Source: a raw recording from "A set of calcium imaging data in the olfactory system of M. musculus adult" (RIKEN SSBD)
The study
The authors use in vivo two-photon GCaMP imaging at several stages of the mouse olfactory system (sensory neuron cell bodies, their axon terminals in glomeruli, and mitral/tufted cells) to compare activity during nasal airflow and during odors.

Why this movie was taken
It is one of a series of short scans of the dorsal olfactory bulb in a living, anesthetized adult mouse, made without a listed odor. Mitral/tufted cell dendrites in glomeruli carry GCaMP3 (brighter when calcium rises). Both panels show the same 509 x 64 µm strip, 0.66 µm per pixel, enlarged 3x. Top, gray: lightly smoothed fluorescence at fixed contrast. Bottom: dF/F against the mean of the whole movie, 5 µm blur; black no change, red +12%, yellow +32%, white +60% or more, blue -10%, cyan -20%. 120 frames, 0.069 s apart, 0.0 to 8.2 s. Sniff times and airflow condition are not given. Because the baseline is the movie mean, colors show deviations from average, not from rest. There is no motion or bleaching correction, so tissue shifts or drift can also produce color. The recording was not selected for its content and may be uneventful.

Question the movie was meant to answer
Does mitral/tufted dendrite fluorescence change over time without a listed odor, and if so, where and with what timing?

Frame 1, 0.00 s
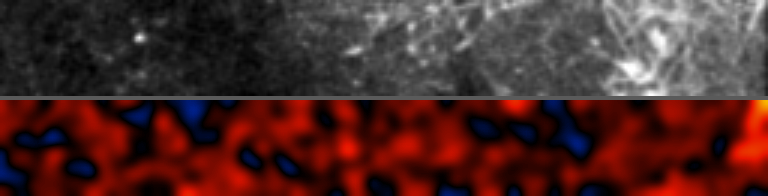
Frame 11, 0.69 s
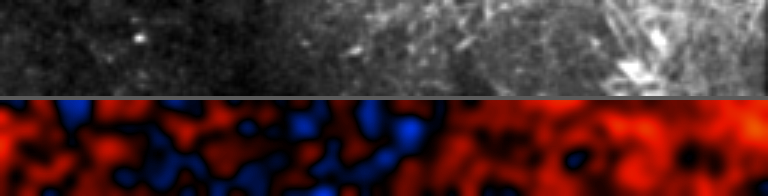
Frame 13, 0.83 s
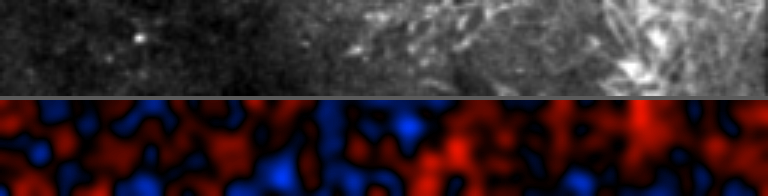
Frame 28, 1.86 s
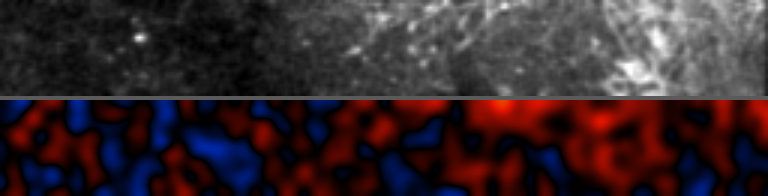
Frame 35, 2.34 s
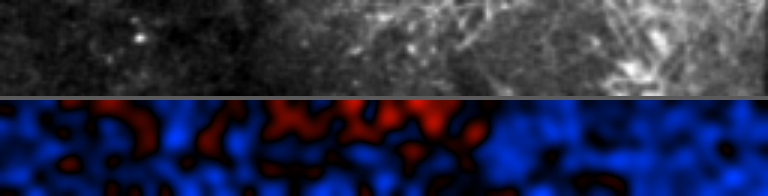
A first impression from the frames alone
Regionally graded pulse near 2.7 Hz without a listed odor. Seen: the dense end alternates between shared excess (0.69, 1.86, 3.72, 5.44, 5.86, 7.72 s) and shared deficit (2.34, 2.76, 4.27, 6.06, 7.24, 8.20 s). The notes measured 22 peaks at a mean 0.37 s interval, with a swing of about 6% in the outer dendrites, 4-5% over the thick dendrites and 4% in the neuropil. Established: breathing at this rate paces mitral/tufted cells in anesthetized mice. Inference: breath-driven sensory input reaches these tufts and drives neighbouring glomeruli unequally. Depth movement with each breath remains the main rival, because the thick dendrites also vary slightly in sharpness.

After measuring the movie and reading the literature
Breath-like pulse in smell-cell dendrites without added odor
In one recording from an anesthetized mouse given no listed odor, the dendrites of the olfactory bulb's output cells brighten about 2.7 times per second, strongly at one end of the imaged strip and weakly elsewhere, at a rate typical of breathing, although breathing itself was not recorded.

What cannot be tested comes first. No breathing trace, airflow-off recording or calcium-insensitive dye accompanies these movies, so the cause of the pulse is inferred.

The pulse itself is seen. Mitral and tufted cells are the output neurons of the olfactory bulb, and here their dendrites at the dense end of one strip brighten and dim at 2.7 Hz. The thick dendrites follow a clock set by the outer dendrites in 22 of 22 cycles, the rounded neuropil in 20 of 22 and the middle dendrites in 14 of 22. Amplitudes are 3.7% (outer), 2.3% (thick), 2.0% (neuropil) and 1.0% (middle); the first three exceed autocorrelated noise, the middle only marginally. The first reader's 22 peaks, 0.37 s interval and 6% swing are reproduced, and the named frames have the stated signs in 6 of 6 and 6 of 6 cases for outer and thick dendrites.

It repeats in 2 of 2 other fast movies, at 2.77 and 2.79 Hz. In movie 65 it is widespread. In movie 51 one glomerulus pulses by 6.0% while the equally bright one beside it shows 1.3%, in 7 of 7 time blocks. That is one pair, but movement or laser flicker would not readily respect such a border.

Movement is nevertheless real. The image shifts sideways by about 0.07 um at the same rate. In the main movie this shift is larger where the pulse is weak than where it is strong, and sharpness has no rhythm in the outer dendrites. Against my reading, sharpness does follow the rhythm in the other two movies, brighter pixels pulse more there, and movement and blur terms can absorb 39-56% of the pulse. Since true brightening also enters those terms, I cannot say how much is movement; depth movement stays at about 0.10 as main cause.

Could the excerpt or processing create it? The movie-mean baseline turns slow drift into red and blue, which inflates some of the largest frames, and blur merges neighbouring structures. Neither makes a 2.7 Hz line. Frames are not duplicated. A heartbeat alias would need to give nearly the same rate at two frame rates. If the archive's frames average two scans, the pulse would be damped, not made.

Breathing is the likely clock: anesthetized rodents breathe at 2-4 Hz, and without odor most tufted and a minority of mitral cells lock to it (PMC7378796). Bulb-wide fluorescence also follows breathing without odor (PMC3610170). The probable source, Iwata et al. 2017, could not be read. The finding is real, probably neural and already known; only this strip's local pattern is unreported in what I could open.

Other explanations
(a) Depth movement as main cause, about 0.10 for movie 87. For: breath-rate sideways motion, sharpness slightly above floor in the thick dendrites of 87 (0.016 vs 0.010), and clearer sharpness rhythm in 65 and 51. Against: outer dendrites, with the largest pulse, show no sharpness rhythm (0.010 vs 0.014), and the glomerulus contrast in 51. Needs an inert dye; not excluded.
(b) In-plane movement as main cause, about 0.03. A 0.036-pixel shift (0.07 um) gives about 0.05% by edge flux versus 3.7%.
(c) Laser or detector flicker, <0.01: severalfold differences at equal brightness.
(d) Heartbeat alias, about 0.02: would have to land on 2.7-2.8 Hz at two frame rates (14.5, 16.4 Hz), and row phase has the wrong sign.
(e) Haemodynamics, about 0.02; weakened by the 51 contrast.
(f) Central rhythm or trace odor in room air rather than mechanical airflow: these movies cannot separate them.

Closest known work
Nearest opened: PMC7378796 (passages). Two-photon GCaMP6f, anesthetized and awake mice, no-odor sniff-locking of sensory terminals, 863 of 1,278 tufted and 315 of 1,770 mitral cells, different phases. Same: no odor, 2-4 Hz, unequal locking. Differs: cell bodies, GCaMP6f and sniff recorded; here dendrites, GCaMP3, no sniff trace. Left as new: only the local map in this strip.
PMC3610170 (opened at passages): mitral/tufted GCaMP2 fluorescence follows breathing even without odor, including non-responding areas; mostly widefield, slower anesthetized breathing (0.79 Hz).
PMC6597857 (opened at passages): clean-air inhalation excites 22 of 231 superficial tufted and 0 of 89 mitral cells and suppresses some; artificial 0.25 Hz inhalation.
Iwata 2017, Neuron: not opened, not available.

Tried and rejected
Whole-frame registration failed on a library keyword, replaced by a gradient fit of shift and blur.
Withdrawn or narrowed on checking: that sharpness barely follows the rhythm holds for 87 but not for 65 and 51; that equal dF/F at all brightnesses excludes bright structures crossing the plane holds only roughly in 87 and fails in 65 and 51; the thick-dendrite lead of 15-18 ms in 87 is not used as evidence; Fisher p values replaced by AR(1) simulations; the pulse waveform's skew (0.27-0.47) is too coarsely sampled to use.
Adverse points kept: the dark left end of 87 has a small phase-locked component (1.1%, 18 of 22 cycles), and dark ends of 65 and 51 give 17 of 22 (p 0.09) and 10 of 19 (p 0.04). In absolute units these are 0.0003-0.0007 against 0.013-0.018 in the strongest regions, as scattered light or residual movement might give. Isolated blocks near F 0.03-0.06 reached 3.0-3.5% and were not interpreted.

